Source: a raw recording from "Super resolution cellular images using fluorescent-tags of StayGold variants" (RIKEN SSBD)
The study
The project collects live-cell images made with fluorescent tags based on StayGold variants, using several kinds of microscopy and several cell lines. For the chromosome recordings, CAP-H, a subunit of condensin I, was tagged at its own gene by CRISPR-Cas9 in human HCT116 colon carcinoma cells.

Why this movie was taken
It follows tagged CAP-H and DNA in live cells (clone #897) after release from a cell-cycle arrest. The file name suggests a G2 arrest with the CDK1 inhibitor RO-3306; the time between release and the first frame is unknown. Green is CAP-H-td5oxStayGold (tandem-dimer tag, 488 nm excitation); magenta is DNA stained with SiR-DNA (637 nm); overlap appears white. Single panel, spinning-disk confocal, 30 frames, 1 min apart, 0 to 29 min; field 133 µm wide, 0.13 µm per pixel. Each frame is a maximum projection of 13 planes 1 µm apart, so depth is lost and signals at different heights can overlap. Planes were lightly smoothed; contrast is fixed per channel, with no bleaching or drift correction. No stimulus during the movie is recorded. A separate CAP-H-mClover3 movie uses other settings and is not a control.

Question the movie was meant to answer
Where is CAP-H relative to DNA in each cell, and do its distribution and the form of the DNA change over the half hour filmed?

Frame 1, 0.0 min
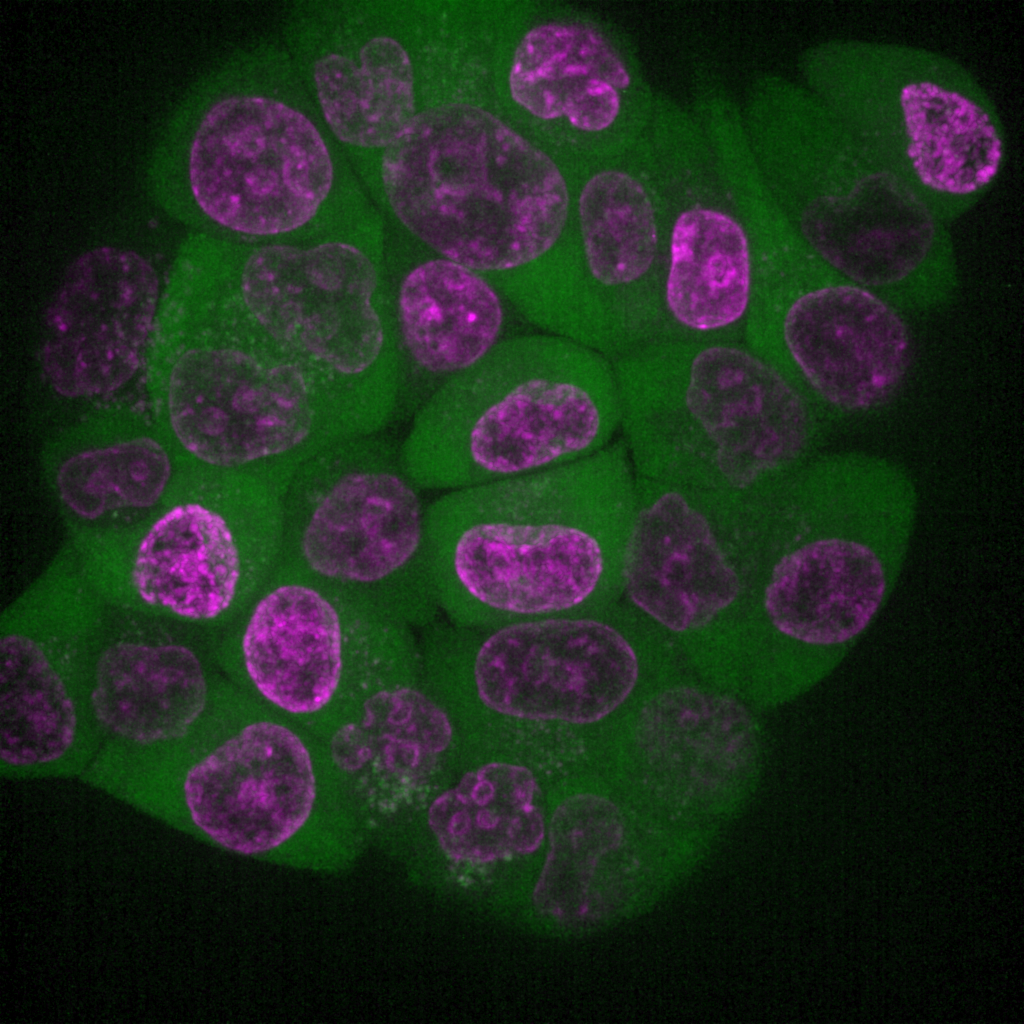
Condensin I is waiting outside the nucleus in nearly all of these HCT116 cells: CAP-H fills the cytoplasm, and the signal over most nuclei is only about a third of that around them, so their envelopes still appear to be intact. CAP-H is the kleisin subunit that bridges the SMC2-SMC4 ATPase pair and recruits CAP-D2 and CAP-G. From other work, the assembled complex extrudes DNA loops that shorten and stiffen mitotic chromosomes. Condensin II is already nuclear and probably begins compaction in prophase, whereas most condensin I gains access only when the envelope breaks down (PMC6028534).

If RO-3306 was used, washing it out frees CDK1 to drive G2 cells into mitosis, so the movie tests when CAP-H meets DNA and how the chromosomes then change.

The cells are not all at the same stage. Most nuclei have interphase chromatin, with a heterochromatin rim and dark nucleolar spaces. Two, one at the colony's upper edge and one on its opposite flank, have bright, coarsely clumped DNA, as in prophase. The upper-edge cell is the more advanced: CAP-H over its DNA already reaches about half the cytoplasmic level, with a few faint spots, so its envelope is probably starting to leak. A few moderately bright, granular nuclei may be following. Several nuclei are lobed, perhaps from earlier faulty divisions. Brightness alone is a weak guide to stage, because SiR-DNA uptake, DNA content and nuclear height also vary.

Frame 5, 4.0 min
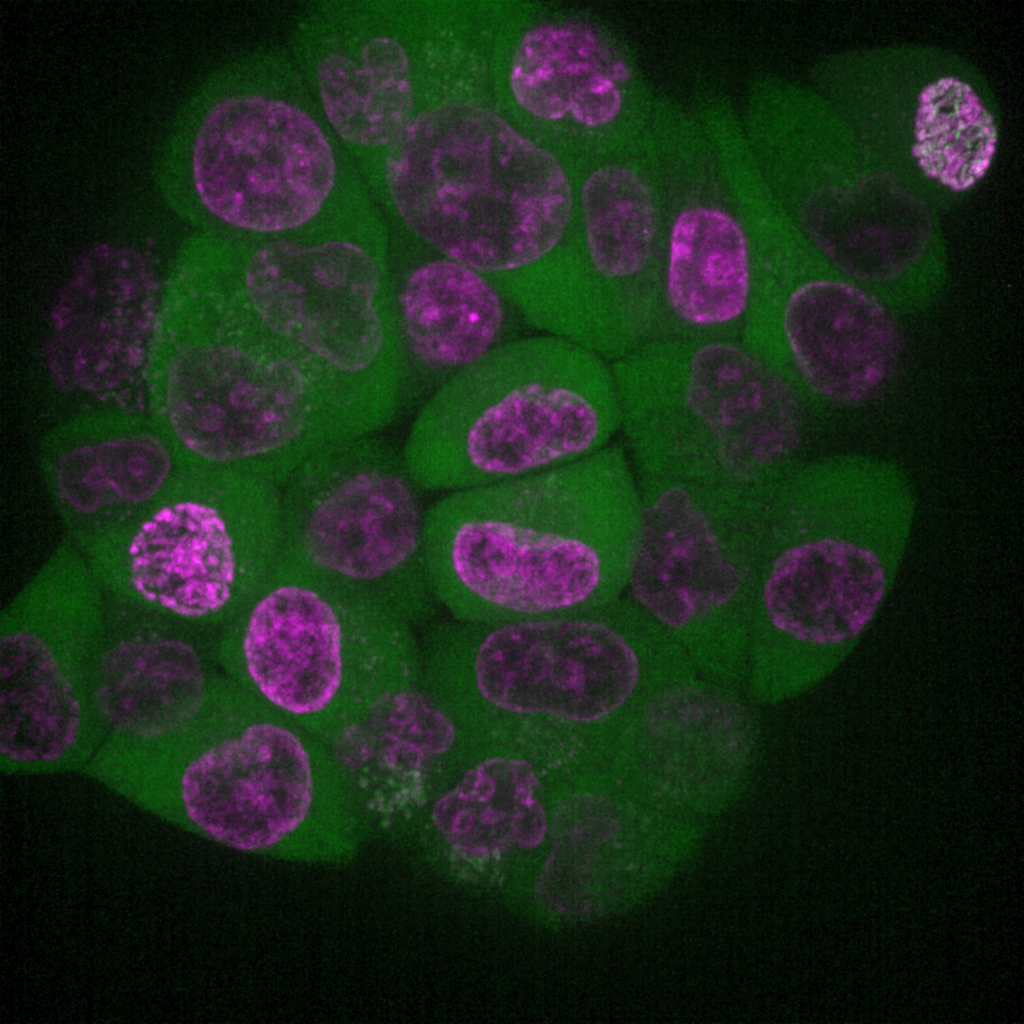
Condensin I is loading onto the chromosomes in the cell at the colony's upper edge. CAP-H already forms short stretches on its DNA at 1 min, equals the surrounding cytoplasm there by about 2 min, and by 4 min traces bright, narrow threads within the chromosome mass. That cell's cytoplasm loses about a third of its CAP-H signal over the same four minutes, while interphase cytoplasm elsewhere stays level, so CAP-H is mostly moving from an existing pool rather than being bleached or newly made. The nuclear envelope has probably broken down, though no marker shows it. In other work, CDK1 phosphorylation of CAP-H's N-terminal tail also helps condensin I load (PMC9797191). The threads fit condensin gathering along chromosome axes to organise loops, while the DNA resolves into separate strands and draws into a more compact mass.

This cell is at the prophase to prometaphase transition. The second condensing cell is behind it: its DNA is becoming more distinctly thread-like, but CAP-H remains largely cytoplasmic, with only a slight rise over the DNA. The other cells still exclude CAP-H, so entry is timed cell by cell.

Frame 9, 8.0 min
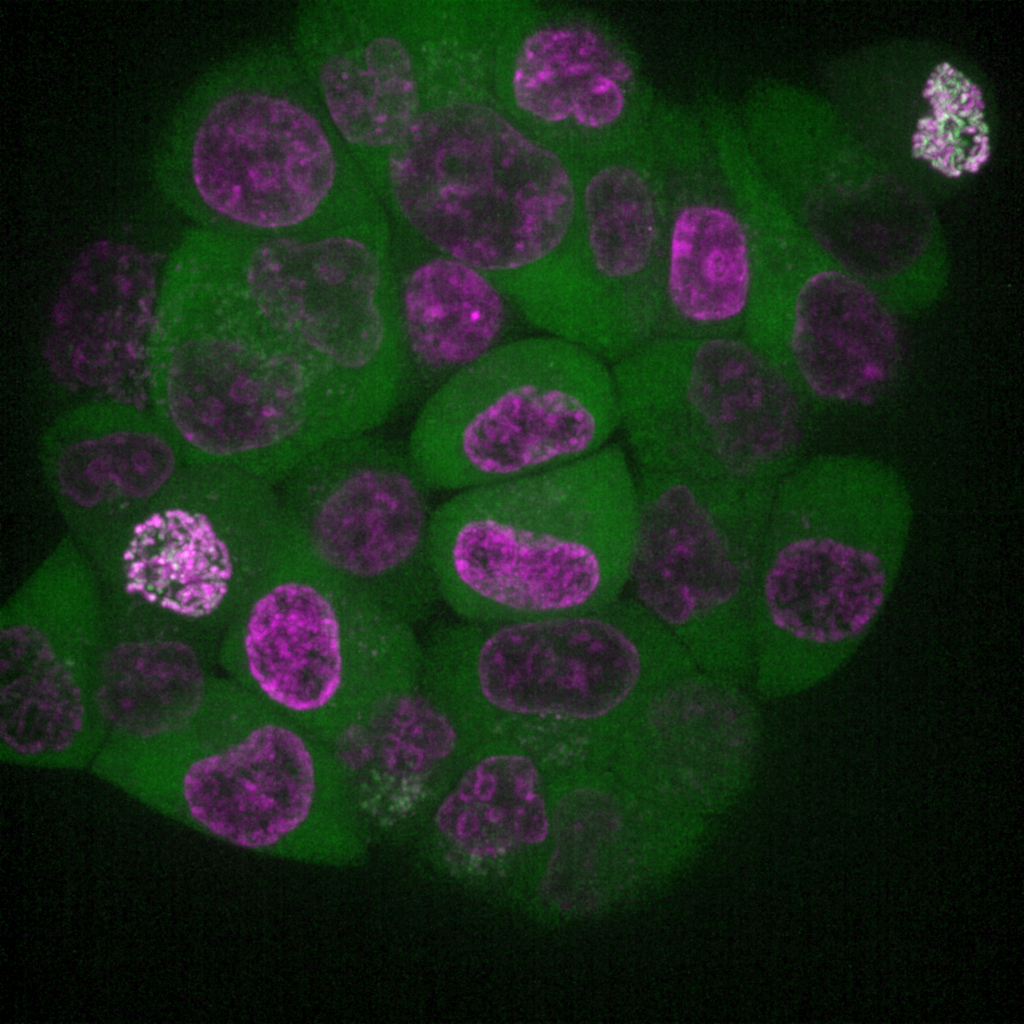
Condensin I is now loading in the second condensing cell, on the colony's other flank, a few minutes behind the first. Its DNA was already separated into short, thick threads while CAP-H was still mostly outside, so the earliest compaction did not need bulk condensin I; condensin II probably did much of it. The dark nuclear shadow in the CAP-H signal fills in from about 3 min. The first spots on the threads show at about 5 min, and by 8 min CAP-H is strong there, as spots and short segments, while the cytoplasm dims. Entry therefore builds over several minutes from an existing pool, which would fit an envelope that leaks before it is fully lost. Nuclear shrinkage and overlying cytoplasm in the projection could add to the gradual rise.

The first cell has moved into what looks like prometaphase. CAP-H still marks its chromosomes, which now form shorter, coarser segments, and the smooth oval mass has become indented and irregular. Continued loop compaction could shorten them, while spindle forces may be rearranging them, though microtubules are unlabelled.

The remaining cells still exclude CAP-H, including the granular nuclei I thought might follow.

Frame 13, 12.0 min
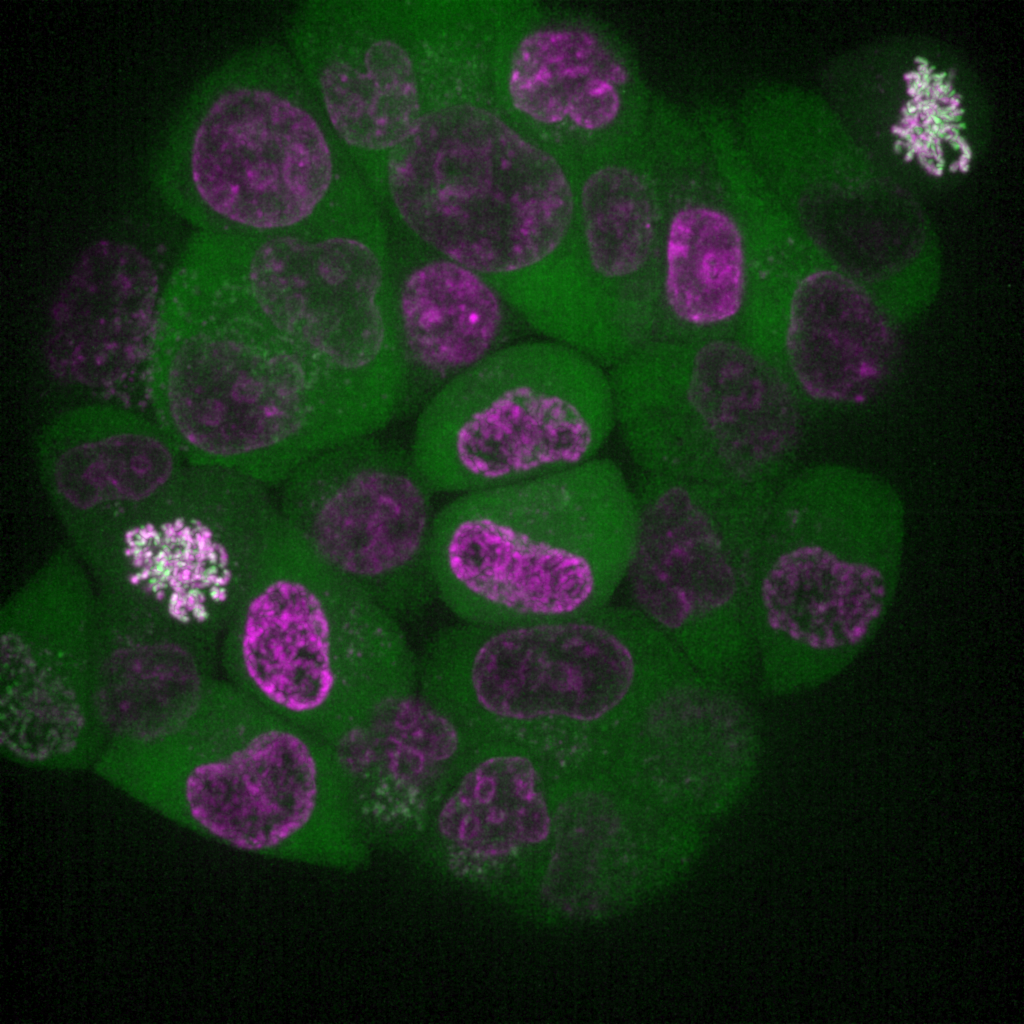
A third cell, at the colony's edge beside the second condensing cell, is now loading condensin I. CAP-H becomes visible as fine spots and short threads on its DNA at 10 to 11 min and is clear by 12 min, while its cytoplasm dims. Its faint SiR-DNA staining hid its progress.

The first cell's chromosomes are drawing into a narrower, elongated cluster with arms projecting and one bent arm trailing at an end, as expected when spindle microtubules (unlabelled) begin to capture and gather them. The second cell's rounded mass opens between 10 and 12 min into an irregular cluster with protruding arms, repeating the first cell's move into prometaphase. CAP-H stays on the chromosomes in both, where it probably helps them resist pulling.

The two central nuclei, the bright nucleus beside the second cell, and one near the opposite edge now have coarser, more thread-like DNA, so they are advancing through prophase. CAP-H is still mostly outside, but in the opposite-edge cell its nuclear shadow is filling and the first faint spots show at 12 min. The bright nucleus and the angular cell at the colony's lower edge each develop an indentation between 8 and 12 min, which may be where a centrosome presses on the envelope before it opens.

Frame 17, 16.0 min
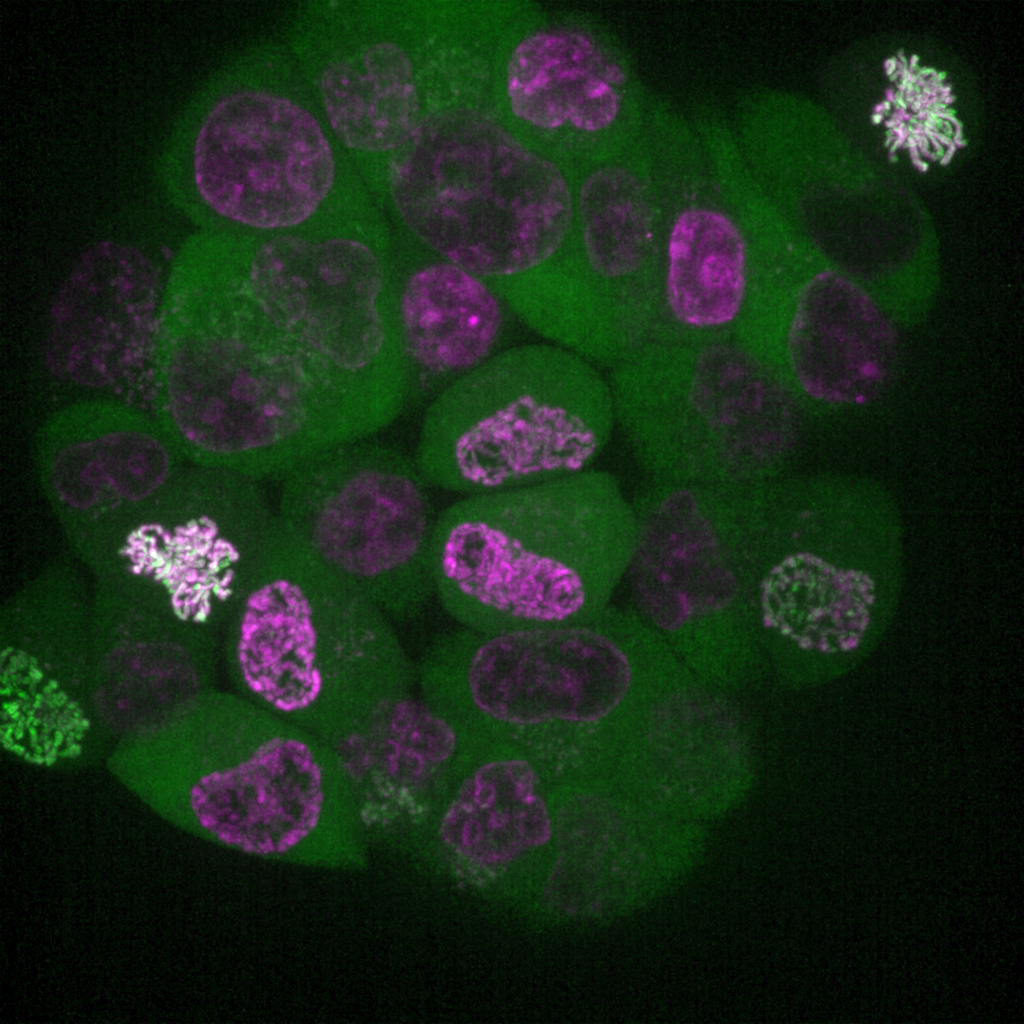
A fourth cell, the one near the edge opposite the third, is now loading condensin I. Its DNA was already thread-like with CAP-H mostly outside. Faint CAP-H spots spread over the threads at 13 to 14 min and are clear by 16 min as its cytoplasm dims, again fitting gradual opening of the envelope onto partly compacted chromosomes. In the third cell, CAP-H rises steadily over all four minutes into bright short segments.

Two more cells begin. In the bright nucleus beside the second cell and in the upper of the two central cells, the CAP-H shadow over the nucleus fades from about 12 to 14 min, spots appear on the threads at about 15 min, and both show faint threads by 16 min. The lower central cell has coarse threads, but CAP-H inside its nucleus is only about half the cytoplasmic level and not yet on the threads.

The first cell's narrow cluster opens between about 13 and 16 min into a rosette of distinct arms pointing outward, so the narrowing was not a lasting plate. A rosette is a typical early prometaphase arrangement, when kinetochores ride laterally on the nascent spindle (PMC5832872), and polar ejection forces may be pushing arms out. The second cell's chromosomes remain in an irregular prometaphase cluster.

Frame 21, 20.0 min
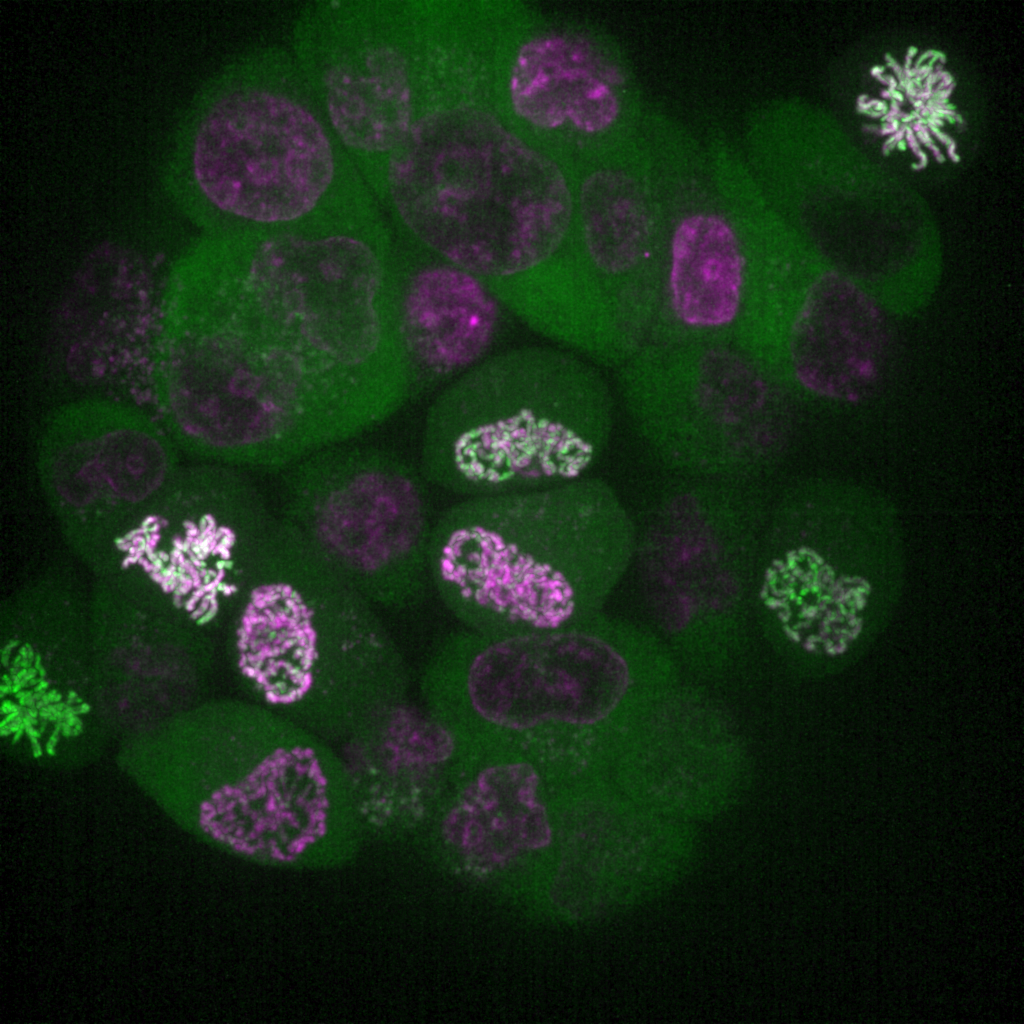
Condensin I keeps building up on the chromosomes of the two cells that began at about 15 min, and the lower central cell joins them, almost as a wave. In the upper central cell CAP-H brightens steadily from faint threads into distinct segments by 20 min, and the bright nucleus beside the second cell follows the same course. In the lower central cell the first spots appear at about 17 min and fine threads by 18 to 19 min as its cytoplasm dims. Their close timing fits a shared release from arrest, with small cell-to-cell delays.

The angular cell at the colony's lower edge begins to round up and its DNA becomes more thread-like. From 18 to 19 min the CAP-H shadow over its nucleus fades without any pattern on the DNA, and at 20 min the first faint spots sit on the threads, so CAP-H spreads into the nuclear space before it gathers on chromosomes.

The first cell's arms now radiate clearly around a small central gap, a prometaphase rosette probably seen end-on along the spindle. The third cell's mass opens into projecting arms, about 8 min after loading began. No cell has separated its chromatids.

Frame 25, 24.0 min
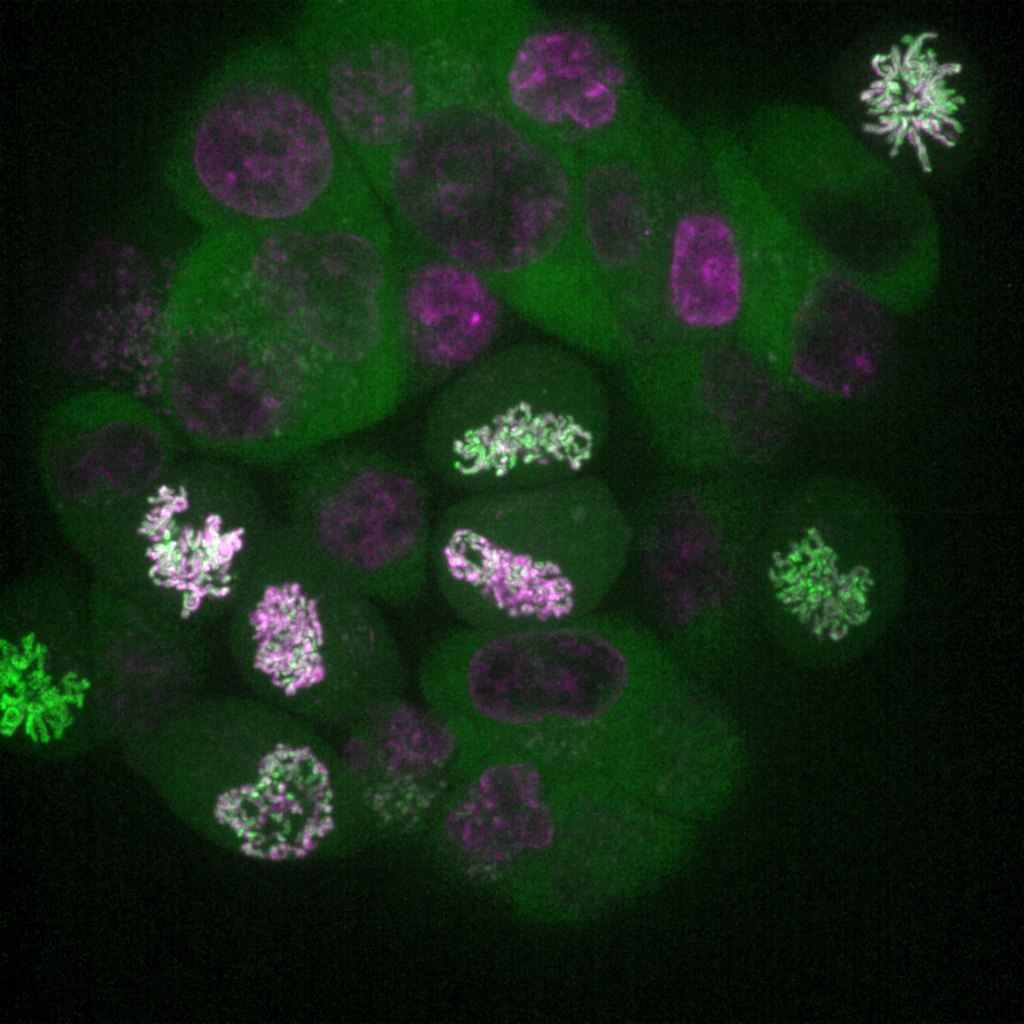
Condensin I now gathers on the chromosomes of an eighth cell, the angular one at the colony's lower edge. Its DNA was already thread-like with CAP-H outside. The faint spots of 20 min spread along the threads at 21 to 22 min and form bright segments by 24 min, while the cytoplasm dims. Its chromosomes line the rim around a sparse interior, probably keeping their prophase position along the former envelope.

Cells that loaded earlier are entering prometaphase. The fourth cell's lobed mass opens into projecting arms, and the upper central cell and the bright nucleus beside the second cell lose their smooth outlines by 22 to 24 min. Across cells, this comes roughly 7 to 10 min after CAP-H spots appear, probably as spindle forces act on compacted chromosomes. The lower central cell, which started about 2 min after its upper neighbour, is still compact as CAP-H builds up.

The first cell remains a rosette at least 24 min after loading began, without chromatid separation, so its spindle checkpoint is probably still unsatisfied. Most upper nuclei stay interphase-like and exclude CAP-H; perhaps they were not in G2 at release.

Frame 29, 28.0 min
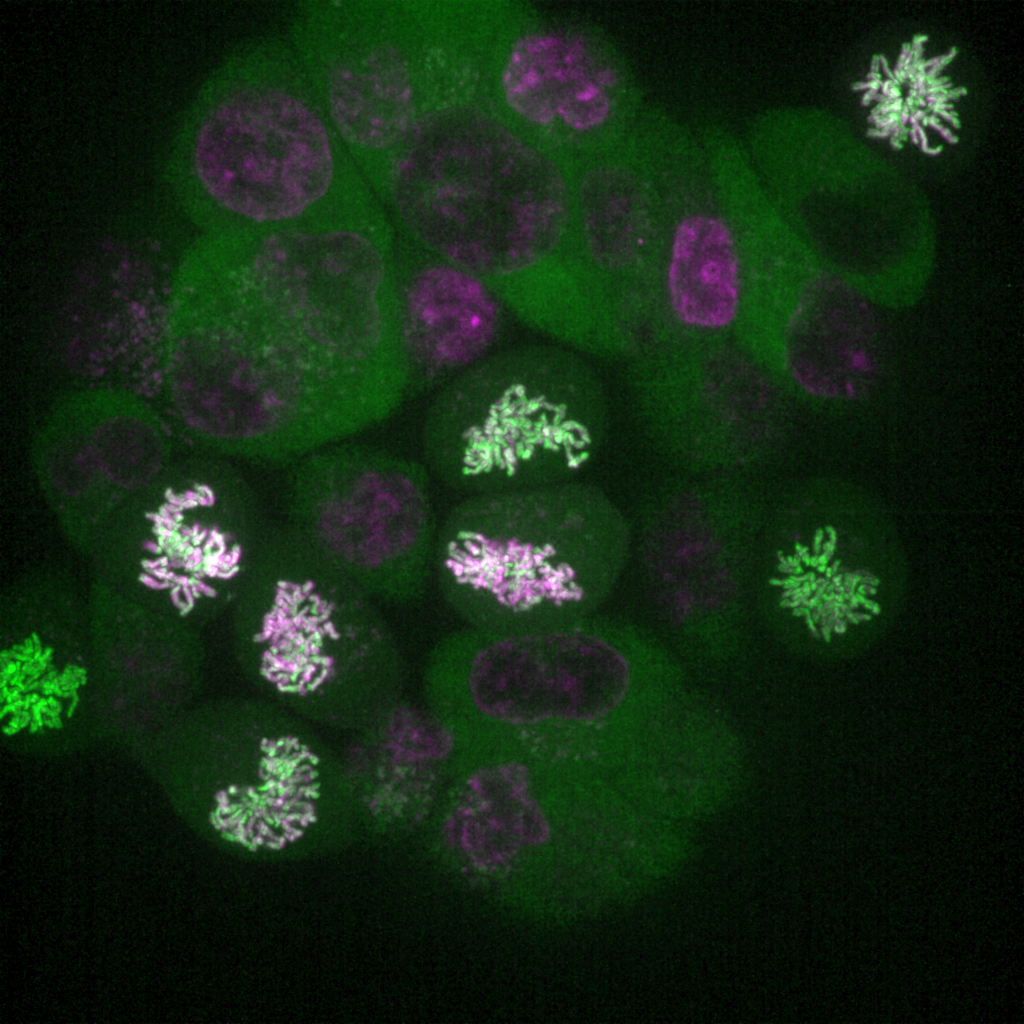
The newly loaded cells pass into prometaphase, and no ninth cell begins loading. In the angular lower-edge cell, chromosomes leave the rim: the sparse interior persists at 25 min, fills by 26 to 27 min, and the mass becomes a notched crescent of rods, many pointing outward, by 28 min. This starts roughly 6 to 7 min after CAP-H spots appeared. The spindle is probably pulling chromosomes off their former envelope positions. The notch deepens an indentation this nucleus already had in prophase, so it may mark where a spindle pole presses in, though neither pole nor microtubules are labelled.

The lower central cell is catching up: CAP-H strengthens along its threads, and free arms project from about 26 min. Arms also spread from the bright nucleus beside the second cell, while the upper central cell's chromosomes bend into an arch. CAP-H marks individual rods, consistent with condensin I along chromosome axes.

The first cell remains a rosette at least 28 min after loading began, but its centre is not static: chromosomes crowd into the small gap at 25 to 27 min and leave only a narrow, off-centre hole at 28 min. No cell shows a settled plate or chromatid separation, so CAP-H's fate at mitotic exit remains untested. Interphase-like nuclei still exclude it.

